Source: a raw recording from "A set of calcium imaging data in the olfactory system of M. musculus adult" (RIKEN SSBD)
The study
In vivo two-photon GCaMP imaging of the adult mouse olfactory system (sensory neuron cell bodies, their axon terminals in glomeruli, and mitral/tufted cells), comparing activity during nasal airflow and during odors at several dilutions.

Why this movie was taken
It is one recording of many in the odor series, not chosen for what it shows, and may be uneventful. A tracheotomized mouse expresses GCaMP3 (brighter when calcium rises) in mitral/tufted cells, thought to be dendrites in glomeruli. The odor, guaiacol 1:1000, is read from the file label. Exposure lasts 12 s; onset near 55 s (so end near 67 s) is inferred, not recorded. Artificial sniffing, one cycle per 0.6 s, is also inferred. Both panels show the same 410 x 24 µm strip (0.66 µm per displayed pixel). Top: gray fluorescence. Bottom: dF/F against the mean of 48-53 s, blurred by 4 µm: black no change, red +30%, yellow +80%, white +150% or more, blue -25%, cyan -50%. Frames are 0.104 s apart, each the mean of 3 scans, from 48.0 to 75.8 s of an 81 s recording. There is no motion or bleaching correction and no detector offset subtraction, so movement or drift can alter dF/F.

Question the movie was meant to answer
Does fluorescence in the strip change around the odor exposure or with the sniff cycle, and if so where, when and in which direction?

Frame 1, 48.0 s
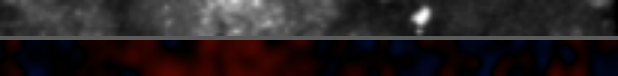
Mitral and tufted cells are the olfactory bulb's output neurons. In the mouse, each typically sends one apical dendrite into a single glomerulus, where its tuft receives glutamate from sensory axons that share one odorant receptor. Periglomerular and short-axon cells add inhibition, so an odor can excite some tufts and suppress others. Airflow alone can also drive sensory neurons mechanically, giving tufts a sniff-locked rhythm. GCaMP3 reports the resulting calcium, but its slow decay should blunt a 0.6 s cycle. Guaiacol, expected near 55 s, will test which tufts here receive its input and whether they gain or lose calcium.

For now the tufts are in their pre-odor state. The brightest, grainy neuropil, roughly 90 µm across, is probably the dendritic tangle of one glomerulus, with dimmer neuropil beside it that may belong to neighbours. Farther along, an isolated bright body about 13 µm wide could be a cell body loaded with indicator, though its identity is uncertain. The glomerulus-like neuropil sits modestly above its own 48-53 s mean, while the darker tissue shows only a weak mosaic of ups and downs, probably noise. That excess may be ongoing airflow-driven or spontaneous activity, but one frame cannot separate these from slow drift or movement.

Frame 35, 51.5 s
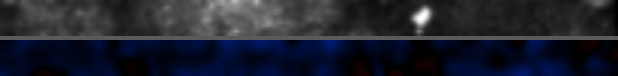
Before odor, the mitral/tufted dendrites of the central glomerulus pulse rhythmically, gaining and losing calcium together about every 0.6 s. Six pulses peak at 48.1, 48.7, 49.2, 49.9, 50.5 and 51.1 s, each swinging from about 10% below to 10% above the mean. The period matches the inferred sniff, so each inhalation of odorless air probably drives a volley of receptor input, and GCaMP3 follows it despite its slow decay. In other work, odorless airflow activates sensory axons in about half of glomeruli, to differing degrees [PMC13116878].

The dimmer flanks pulse in step with the bright core across roughly 150 µm, so they probably belong to the same glomerulus. The far-end neuropil and the tissue beyond the bright body swing only about 2-5%, so airflow drives them weakly. The dark gap and the bright body hold within about 1-2%, which argues against tissue movement as the source of the rhythm. At 51.5 s the central tufts are climbing out of a trough, not being inhibited.

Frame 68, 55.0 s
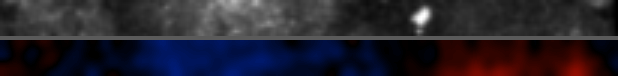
The dendrites beyond the bright body start to gain calcium at 55.0 s, at about the inferred odor onset. A dim stretch about 100 µm wide rises by about 7% on average, up to 15% in places, having stayed near baseline at 54.9 s. It is probably a second glomerulus, and this may be its tufts' first response to guaiacol. One frame cannot yet exclude a spontaneous burst.

The central tufts meanwhile keep their 0.6 s rhythm without a break, peaking near 10% above the mean at 51.6, 52.3, 52.9, 53.5, 54.0 and 54.7 s and falling 10-13% below it in between. Their airflow drive is therefore steady right up to the odor, and their low reading at 55.0 s is an ordinary trough. At 52.1-52.2 s the tissue jolted by about 1 µm and returned within 0.2 s, yet the rhythm ran through it unchanged. The pulsing stops sharply at two limits about 150 µm apart, which supports one glomerulus, and the far-end neuropil behaves mostly separately.

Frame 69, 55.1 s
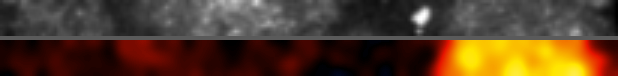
The dendrites beyond the bright body now respond strongly. Their calcium signal climbs from about 7% above baseline to roughly 60-90% within 0.1 s, far beyond the pre-odor swings, so guaiacol input now looks more likely than a spontaneous burst. The neuropil itself brightens while the bright body keeps its place and intensity, which argues against movement.

The rise fills about 100 µm almost at once and falls off steeply at both sides, supporting a separate glomerulus. Its tufts were probably driven together by sensory axons sharing a guaiacol-sensitive receptor. In other work, glutamate spillover, gap junctions and external tufted cells help synchronize tufts within a glomerulus; this movie cannot separate their contributions.

The central neuropil also moves, from about 7% below its mean to 6% above it. This rise arrives on the schedule of its 0.6 s rhythm and within its usual size, so it is so far the next airflow-driven pulse rather than an odor response. It shows no odor-evoked suppression.

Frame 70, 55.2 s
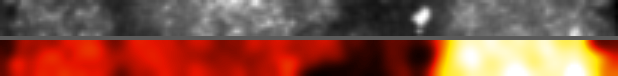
The response now spreads to more tufts. Dendrites in the glomerulus beyond the bright body keep gaining calcium, reaching roughly 115-150% above baseline, while the far-end tufts climb from about 6% to 29% within 0.1 s. The central tufts reach about 23%, twice the height of their ordinary airflow pulses. Their rise began as a scheduled pulse, and guaiacol now appears to add to it, so the weaker two glomeruli probably join about 0.1 s after the strongest one.

Sensory axons with lower guaiacol sensitivity would probably recruit their tufts later and less strongly in the same inhalation. Excitation relayed between glomeruli could also contribute. Scattered light from the strong glomerulus explains it poorly, because the dark gap nearest that glomerulus rises much less than the neuropil farther away. The bright body stays in place with little change, arguing against movement. No tufts show suppression yet.

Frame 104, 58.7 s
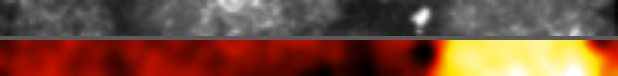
The tufts take up guaiacol as a train of pulses, one about every 0.6 s, whose height falls while the odor is presumably still present. The far-end tufts peak at about 51%, then 77% at 55.9 s on the second pulse, then 56%, 48% and 43%, levelling near 40%. They lose about half of each gain before the next. The central tufts peak at 37%, 43% and 40%, then slip to 28% by 58.9 s, with pulses no taller than their airflow rhythm before odor, only lifted. The far-end tufts, which barely pulsed in clean air, change sharply at their border with the central ones, so they probably form a third glomerulus.

The strongest glomerulus exceeds the display limit until about 57 s; its raw fluorescence peaks at 55.9 s and then fades. Its pulses emerge below the limit with troughs at 131%, 113% and 94%, and it reads about 118% at 58.7 s, rising again.

Receptor adaptation, synaptic depression and periglomerular inhibition of axon terminals could all lower the peaks. The bright body and dark gap rise only about 15% and fade too, perhaps from out-of-focus light. No tufts fall below baseline.

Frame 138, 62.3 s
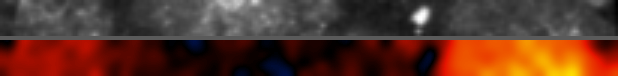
The tufts keep pulsing every 0.6 s during the presumed odor exposure, but the three glomeruli adapt differently. The strongest one declines smoothly: its peaks fall from about 140% above baseline at 58.8 s to 99% at 61.8 s and its troughs from 94% to about 50%. The pulses themselves stay near 45-50%, so most of the loss is in the sustained level beneath them. The central tufts fall from a cycle average near 18% to 7%, their pulses shrinking only slightly.

The far-end tufts instead hold a steady cycle of about 17-45%, averaging 30%, so after the onset burst each inhalation keeps driving them equally well. Their steadiness argues against bleaching or general drift causing the losses. In other work, glutamate input to these tufts can adapt in some glomeruli and hold in others for the same odor [PMC8059884], so receptor adaptation that differs between inputs would fit.

The strongest glomerulus also fades unevenly, averaging about 80% on the side away from the bright body and 70% nearer it. The central tufts' troughs near or just below baseline remain shallower than before odor, so they are not suppression.

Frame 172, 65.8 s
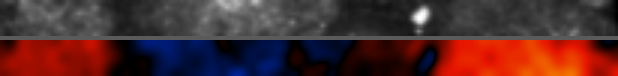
The central tufts return to roughly their pre-odor average while both neighbouring glomeruli stay excited. Their calcium still pulses every 0.6 s, from about 5-7% below baseline to 10% above it, and the cycle average settles from 4% to 2%. The troughs are shallower than in clean air and the peaks about the same, so this is an adapted response over a continuing airflow rhythm, with no sign of inhibition. The pulse is about 16% tall against 20% before odor, so its drive is only modestly reduced.

The far-end tufts keep swinging between about 15-20% and 40-49%, with no further adaptation. The strongest glomerulus still pulses by nearly 40%, but its peaks sink from about 90% to 72% and its troughs from 48% to 36%, so guaiacol input persists and weakens slowly. Its side away from the bright body stays the more active one.

In other work, glomerular habituation over a 30 s odor came from the receptor neurons rather than bulb circuits [PMC4585128]. Adaptation there could explain the losses, provided it differs between receptor types, as the unmatched courses here require.

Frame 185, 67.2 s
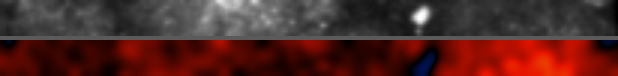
The odor-driven input ends, while airflow drive carries on. The two excited glomeruli give their last two large pulses, at 66.0-66.1 and 66.6-66.7 s, with the strongest reaching about 73% and 66% above baseline and the far-end tufts 47% and 41%. From 66.8 s both simply fall. At 67.0-67.2 s, when the next pulse should be building, the strongest glomerulus keeps sinking to about 26% and the far-end tufts to 7%. This is 12 s after the first rise, matching the inferred end of exposure.

The central tufts show that inhalation itself has not stopped. They pulse on schedule, from 10% below baseline at 66.9 s to 10% above at 67.1 s, about the size of their clean-air pulses. Their drive is therefore mostly odorless airflow, and they recover it as guaiacol leaves. Release from adaptation or from lateral inhibition could explain that.

The missing pulses in two glomeruli beside a kept pulse in the third argue against tissue movement, although the bright body's shaded edge shows a shift of under 1 µm.

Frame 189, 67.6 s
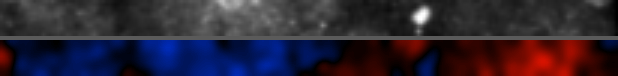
The excited tufts now clear their calcium without new pulses, while the central tufts complete an ordinary sniff cycle. The far-end tufts cross baseline at 67.3-67.4 s and settle about 7% below it, their first clear drop under the pre-odor mean since the response began. The strongest glomerulus falls smoothly from about 25% to 14% above baseline, its side away from the bright body still near 20% and the nearer side about 8%. A smooth decay fits calcium clearance after drive has stopped.

The central tufts fall from about 10% above baseline to 9% below, but this is the trough of their 0.6 s airflow rhythm, as deep as those before odor. Their mean level is unchanged, so no undershoot is shown there.

The far-end drop therefore stands out. Adapted receptor axons with less resting activity could produce it, as could lingering inhibition from short-axon and periglomerular cells. Movement explains it poorly, because the neuropil texture holds its place.

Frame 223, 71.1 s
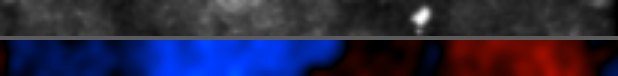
After the odor, the central tufts gradually lose both their resting calcium and much of their airflow response, while the strongest glomerulus begins to pulse anew. The central pulses at first look normal, peaking 6% above baseline at 67.8 s. From 68.4 s peaks and troughs sink together, to about 13% and 20% below by 70.8-71.1 s. The swing shrinks from 15% to about 8%, except at the edge facing the far-end glomerulus, where it stays near 16%. Weaker receptor input or lasting inhibition could cause this; in other work, suppressed calcium in these tufts nearly always came with reduced glutamate input [PMC8059884].

The strongest glomerulus decays smoothly to about 9% by 68.2 s, nearly missing two pulses, then resumes at 68.4 s with peaks of 18-22% and troughs of 6-9% every 0.6 s. It barely pulsed before odor, so calcium clearance and ordinary airflow drive explain this poorly. Guaiacol retained in the nasal mucus and released with each inhalation is one candidate, sensitized airflow responses another.

The far-end tufts stay about 7-8% low with almost no pulse, so the change differs between glomeruli and is not general bleaching.

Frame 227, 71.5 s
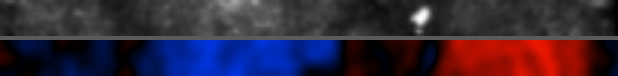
The tufts of the strongest glomerulus take one more inhalation-timed volley of drive more than 4 s after the inferred odor end. Their calcium signal slides from 13% above baseline to a trough of 8% at 71.2 s, then climbs to 19% and 23% at 71.4-71.5 s. This is one beat of the 0.6 s train that has run since 68.4 s, and it matches the earlier beats in size, so the drive is not fading visibly. The rise spans the whole glomerulus and stops at its borders while the bright body stays in place, which fits synchronous dendritic activation better than movement.

The central tufts rise at the same time, from about 20% to 13% below baseline, slightly leading the strongest glomerulus, and the far-end tufts move from 7% to 3% below. All three therefore still feel the same rhythm, probably inhalation. For the central tufts it rides on a lowered level and is less than half its clean-air size, so these cells remain responsive but depressed.

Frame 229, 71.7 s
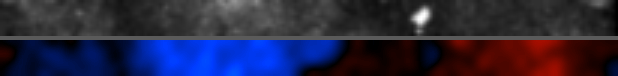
The pulse in the strongest glomerulus ends almost as quickly as it began, as each beat of the 0.6 s rhythm does. Its tufts drop from about 23% above baseline at 71.5 s to 16% at 71.6 s and 12% at 71.7 s, as calcium is cleared between inhalations. At this point about 15% remains on the side away from the bright body and 9% nearer it. That side also kept more signal during the odor, so its tufts may receive somewhat stronger or longer-lasting drive.

The central tufts lose calcium in the same frames, sinking from about 15% to 20% below baseline, and the far-end tufts slip from 3% to 6% below. The shared rise and fall supports a common inhalation-driven input to all three glomeruli. The dark gap and bright body barely change, arguing against a general brightness change.

The central depression persists beneath the pulse, so its cause, lost resting input or lingering inhibition, outlasts each sniff cycle.

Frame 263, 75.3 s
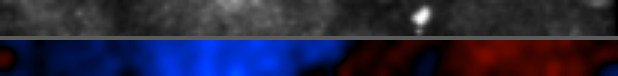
The three glomeruli keep their altered states and go on pulsing about 8 s after the inferred odor end. The strongest one beats at 72.1, 72.6, 73.3, 73.9, 74.5 and 75.0 s, from troughs of 3-8% above baseline to peaks near 16-23%, averaging 12-14%. Six inhalation-timed beats of nearly constant size imply a continuing drive that declines little, from retained guaiacol or from airflow to which its receptors have become more responsive. Calcium clearance alone would not sustain this.

The central tufts stay depressed, swinging between about 13% and 21% below baseline with pulses of 8-9%, less than half their clean-air size. Their average stops falling, at 16-18% below, and shows only a hint of recovery. Lost resting drive from adapted sensory axons, or prolonged local inhibition, could hold them there. The far-end tufts remain slightly low, easing from 6% to 4% below.

Both sides of the strongest glomerulus now average about 12%, so the earlier advantage of the side away from the bright body has gone. Stable neuropil texture argues against movement.

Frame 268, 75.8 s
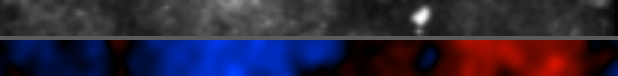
The tufts of the strongest glomerulus still respond to inhalation-timed input almost 9 s after the inferred odor end. Their calcium signal slides from about 10% above baseline to a trough of 5% at 75.5 s, climbs to 15% within 0.1 s, peaks near 21% at 75.7 s and begins to ease. The whole glomerulus rises together while the bright body stays in place. This is a further beat of the same 0.6 s train, about the size of the earlier ones, so the drive has not run down.

The central tufts rise in the same beat, from about 20% to 11% below baseline, then slip again. The far-end tufts move from 7% to 3% below, and the dim band beside the far-end glomerulus briefly passes baseline. The common timing fits inhalation, although airflow itself is not recorded here.

The central depression outlasts each pulse. These tufts still respond, with swings less than half those in clean air, while lost resting drive or inhibition, not distinguished here, keeps their calcium low.

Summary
Mitral/tufted dendrites collect receptor-specific sensory input in separate glomeruli, while local interneurons can shape or suppress it. Before odor, the central tufts pulsed every 0.6 s by about 10% either side of their mean, and their two neighbours hardly pulsed. Near the inferred onset, tufts beyond the bright body rose from 55.0 s and reached about 130% above baseline by 55.2 s. The central and far-end tufts exceeded their usual range about 0.1 s later, peaking at 55.9 s (about 43% and 77%).

All three then pulsed at 0.6 s but adapted differently. The strongest glomerulus fell to a cycle average near 55% by 65.4 s, the far-end tufts held near 30%, and the central tufts returned almost to baseline. After 66.7 s the two odor-excited glomeruli lost their pulses and decayed, while the central tufts kept theirs. From 68.4 s the central tufts sank to an average 16-18% below baseline with smaller pulses, and the strongest glomerulus began new pulses of about 13%, lasting to the end. The far-end tufts stayed 4-8% low.

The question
The movie answers yes on both counts. Around the inferred exposure, three probable glomeruli brighten from 55.0-55.2 s, most strongly beyond the bright body, and the odor-driven part ends near 67 s, 12 s later. The central tufts do not fall below their pre-odor average during the odor; they do so only after about 68.4 s. Fluorescence also follows a 0.60 s cycle, the inferred sniff period: in the central glomerulus throughout, in all three during odor, and in the strongest one afterwards. The dark gap and bright body hardly share it, which argues against movement or uniform bleaching. Three repeat trials of the same field show the same sequence. Without an airflow trace or a blank trial, inhalation and guaiacol remain inferred as the causes.

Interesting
1. The central tufts are lifted during odor, keep normal pulses for about 1.5 s after it, and only then become depressed, with pulses cut from 20% to about 8%. Adapted axons may have lost resting drive, or interneurons may inhibit the tufts. In other work, calcium suppression here nearly always came with less glutamate input [PMC8059884], and mouse bulb activity inverts after odor offset [PMC13066794]. I am confident of the depression and its delay, not of its cause. Glutamate imaging on these tufts and local GABA receptor block would separate these.

2. The strongest glomerulus barely pulses in clean air (about 3%), skips two pulses after the odor, then pulses by about 13% for more than 7 s. Retained guaiacol sampled at each inhalation, or receptors left more sensitive to airflow, could supply input. I am confident of the pulses, not of their source. Pausing the sniffing should stop both; flushing the nose with clean air should abolish only the first.

3. The strongest glomerulus leads the weaker two by about 0.1 s, in this and the three repeat trials. Receptor sensitivity or relayed excitation could explain this. I am fairly confident of the order, but the lag is only about one displayed frame. The central pulses also come about 0.06 s earlier late in the odor than before it, in all four trials, which may reflect odor shifting the timing of airflow drive. Full scan rate and several dilutions would test both.

